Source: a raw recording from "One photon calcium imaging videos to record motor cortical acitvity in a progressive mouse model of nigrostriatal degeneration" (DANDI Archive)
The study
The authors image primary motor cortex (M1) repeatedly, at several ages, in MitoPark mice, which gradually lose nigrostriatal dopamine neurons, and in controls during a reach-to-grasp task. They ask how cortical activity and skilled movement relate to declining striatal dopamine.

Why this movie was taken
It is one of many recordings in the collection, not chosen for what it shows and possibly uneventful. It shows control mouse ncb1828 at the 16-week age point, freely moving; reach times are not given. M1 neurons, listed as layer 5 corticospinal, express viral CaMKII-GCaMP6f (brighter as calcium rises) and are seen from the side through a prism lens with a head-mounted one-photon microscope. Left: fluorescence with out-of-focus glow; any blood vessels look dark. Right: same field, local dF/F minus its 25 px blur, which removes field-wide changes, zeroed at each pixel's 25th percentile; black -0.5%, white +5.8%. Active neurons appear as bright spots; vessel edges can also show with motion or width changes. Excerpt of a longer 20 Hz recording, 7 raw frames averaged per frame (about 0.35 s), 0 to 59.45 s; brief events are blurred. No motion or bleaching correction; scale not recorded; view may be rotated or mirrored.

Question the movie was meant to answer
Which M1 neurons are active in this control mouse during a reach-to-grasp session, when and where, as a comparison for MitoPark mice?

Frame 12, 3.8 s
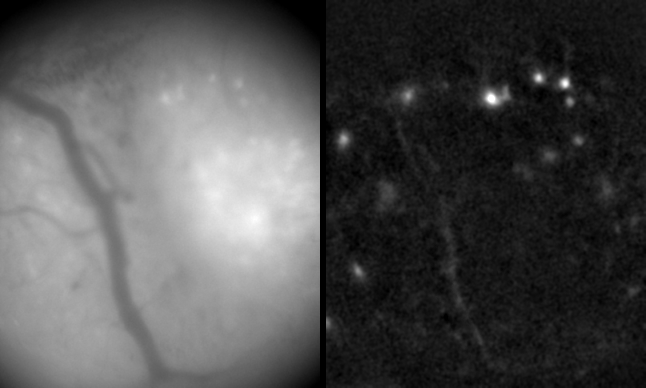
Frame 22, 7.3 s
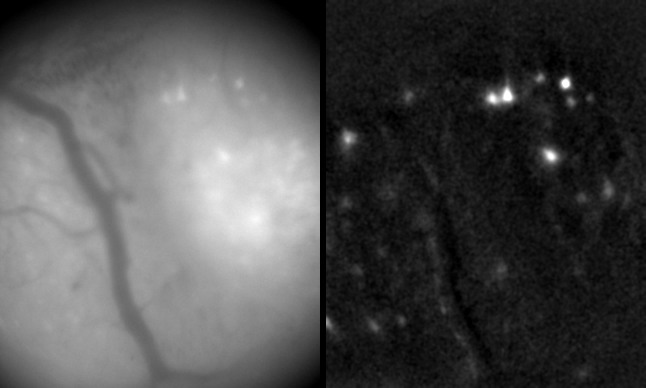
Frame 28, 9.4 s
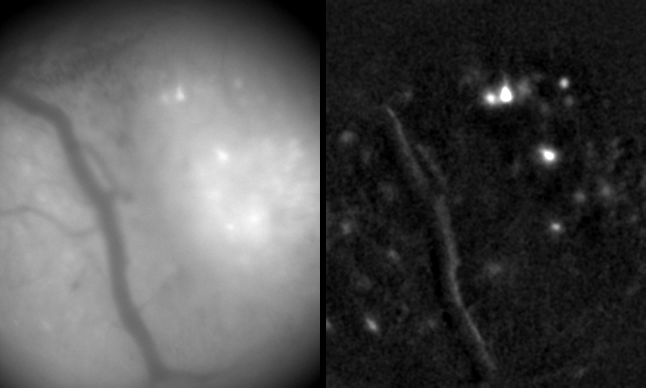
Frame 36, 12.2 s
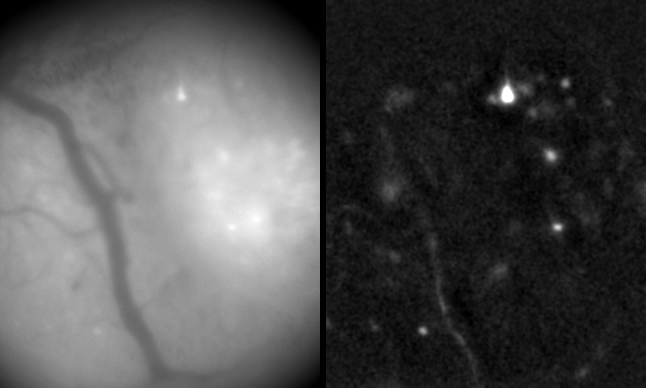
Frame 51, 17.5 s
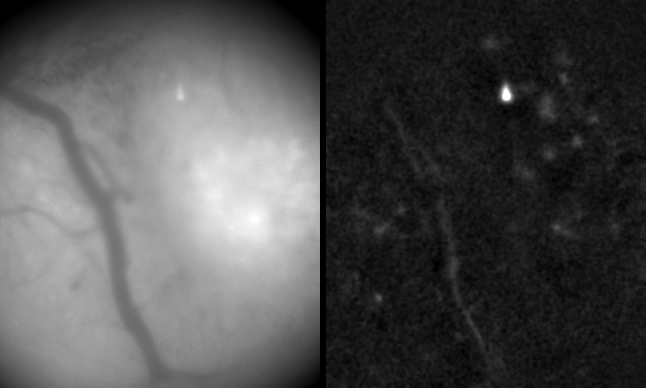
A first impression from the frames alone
Sources active together in the first 13 s are active together again at the end. Seen: four sources at matching places light up within about 4 to 13 s and again within 57.7 to 59.5 s: the deeper-lying neuron, a blurred source below it, the compact cell by the upper vessel, and a spot in the short oblique row across the vessel. The upper-vessel cell peaks earlier than the others in the first episode. The tapered neuron that dominated that episode is missing from the second, and the pyramidal cell of 22 to 28 s is added. Inference: a partly preserved ensemble may be re-entered after about 45 s, as a repeated posture or action might do. The notes treat only single-cell reuse. With so many cells turning over, chance overlap is possible.

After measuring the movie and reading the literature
Same four sources light twice; chance not excluded
Four fluorescent sources in a mouse's motor cortex light up near the start and again at the end of a one-minute clip, but the overlap is only about three sources more than chance predicts, which is too little to show that a cell group was re-entered.

The main limits come first. No reach times or behaviour video accompany this minute, so its cause cannot be tested, and the clip holds only one repeat, cut off while still rising.

What is seen is clear. Four of the four sources the reader named glow twice: the deeper neuron, the blurred source, the cell beside the upper vessel and the spot in the oblique row peak at 4.5-10.5 s and again at 57.7-59.5 s. Their outlines match between episodes (r = 0.86-0.98, within about 1 px). The bright tapered neuron is absent the second time and the pyramidal cell is added, as reported. Shifts are at most 1 px and no frames repeat. The signals are therefore real, though the blurred source may mix cells at several depths. The vessel cell also fires at 19.9 s without fresh rises in the deeper neuron or row spot, which argues against a fixed unit.

Whether the group is more than coincidence is open. Of 114 extracted sources, 21 rise at the end and 24 in the early episode; six are shared, against 4.4 expected from counts and 3.3 from shifted traces (p = 0.26 and 0.07). A fairer test matches sources by how often they fired earlier. It gives six shared against 2.8 expected (p = 0.03) if the early window is taken as fixed. But that window was chosen because it matched; letting it vary gives p = 0.066, or 0.20 once neighbours are thinned. Across six other thresholds the free-window p runs from 0.046 to 0.53. Onset order among the six is not kept.

The negative side is weak too. Starting from chance, the free-window test finds four added shared sources only 40% of the time. A stricter null that found nothing is probably too conservative, so I no longer rely on it.

In the other movies, none of five shows an early-versus-end excess. Four of five show some earlier window resembling the end at p < 0.05, falling to two of five after thinning. Occasional partial recurrence therefore may not be special to this clip.

The source preprint, PMC13252005, studies grasp-aligned cells and week-to-week stability; the passages read report no recurrence within a session. The nearest paper, PMC11057506, found that striatal cells in freely moving mice join repeats of a behaviour unreliably, with overlap barely above random. Stable movement-related subsets in motor cortex are known (PMC10601372).

Shown: four sources active twice in one movie. Inferred: chance overlap (about 50%) or weak recruitment by a repeated action or state (about 42%). A re-entered ensemble is not established.

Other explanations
(1) A repeated action, posture or state recruits some of the same movement-related cells, without a fixed ensemble: about 42%. For: fixed-window excess of about 3 sources; the source paper decodes reaches from M1 populations. Against: free-window p 0.066-0.20 at the main setting, no behaviour, order not kept.
(2) A specific ensemble re-entered as a unit: about 4%. For: the four rise within several seconds, twice. Against: 18 of 24 episode-1 sources missing, 15 of 21 end sources new, one member fires separately at 19.9 s.
(3) Optical or processing artefact creates the co-activity: about 4%. Against: footprints coincide within about 1 px at r = 0.86-0.98; shifts at most 1 px; traces come from the left panel, not the dF/F panel; 35-65 px or more separate the sources. One-photon projection can mix depths, so the blurred source is not shown to be one cell. Seven-frame averaging (0.35 s) cannot create spots seconds long but blurs onset order. Excerpting matters most: the clip ends while the second episode is still rising, and a 60 s excerpt gives one repeat only.

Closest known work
Nearest: PMC11057506 (Tiroshi 2024, opened). One-photon GCaMP6f in freely moving mice, striatum; individual neurons respond unreliably to repeats of the same behaviour, and overlap across sessions is only slightly above random (9% vs 6%). Same: partial, weak overlap. Differs: striatum, known behaviour, many events.
PMC13252005 (source preprint, opened): same data type, grasp-aligned; no within-minute recurrence in the passages read.
PMC10601372 (2023, opened): a subset of L5a IT neurons in forelimb M1 has high trial-to-trial correlation; IT cells, two-photon, movement-aligned.
PMC10175564 (2023, opened): corticospinal cells temporally active in precision pull; activity correlation across pulls trended upward there and was largely unchanged in the adaptive task.
PMC8376248 (2021, opened): ensembles in visual cortex L2/3, tested with circular-shift surrogates.
Left as new: nothing established; only this unreported instance in one clip.

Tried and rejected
- My earlier use of the count-preserving swap null as decisive (end-window p = 0.45, overlap 3 vs 2.1, p = 0.36; best pair p = 0.97; mean square p = 1.000). It scatters events that really fall in adjacent windows, so it likely inflates similarity at long lags and is conservative (inference). Replaced by the event-matched permutation.
- My earlier statement that two planted sources are detected: those were added on top of the six already shared, and even with none added the fixed p was 0.03. Replaced by planting from a chance baseline.
- Circular-shift all-pairs test: mean top-20 similarity in the main movie above null (p = 0.000), best pair not (p = 0.125). This favours some recurrence in the clip generally but does not concern the named episodes.
- Neighbour thinning at 12-24 px: shift p 0.02-0.40, hypergeometric p 0.21-0.75. The hypergeometric test is conservative because sources active only at the end cannot overlap.
- Halo below the deeper neuron (224,182) as the 'blurred source': only 0.50% and 0.99%; (172,269) fits better.
- Preserved order of shared sources: not found.
- Matching the sources at 18 weeks: registration r = 0.77 with 14 px shift; weak traces.

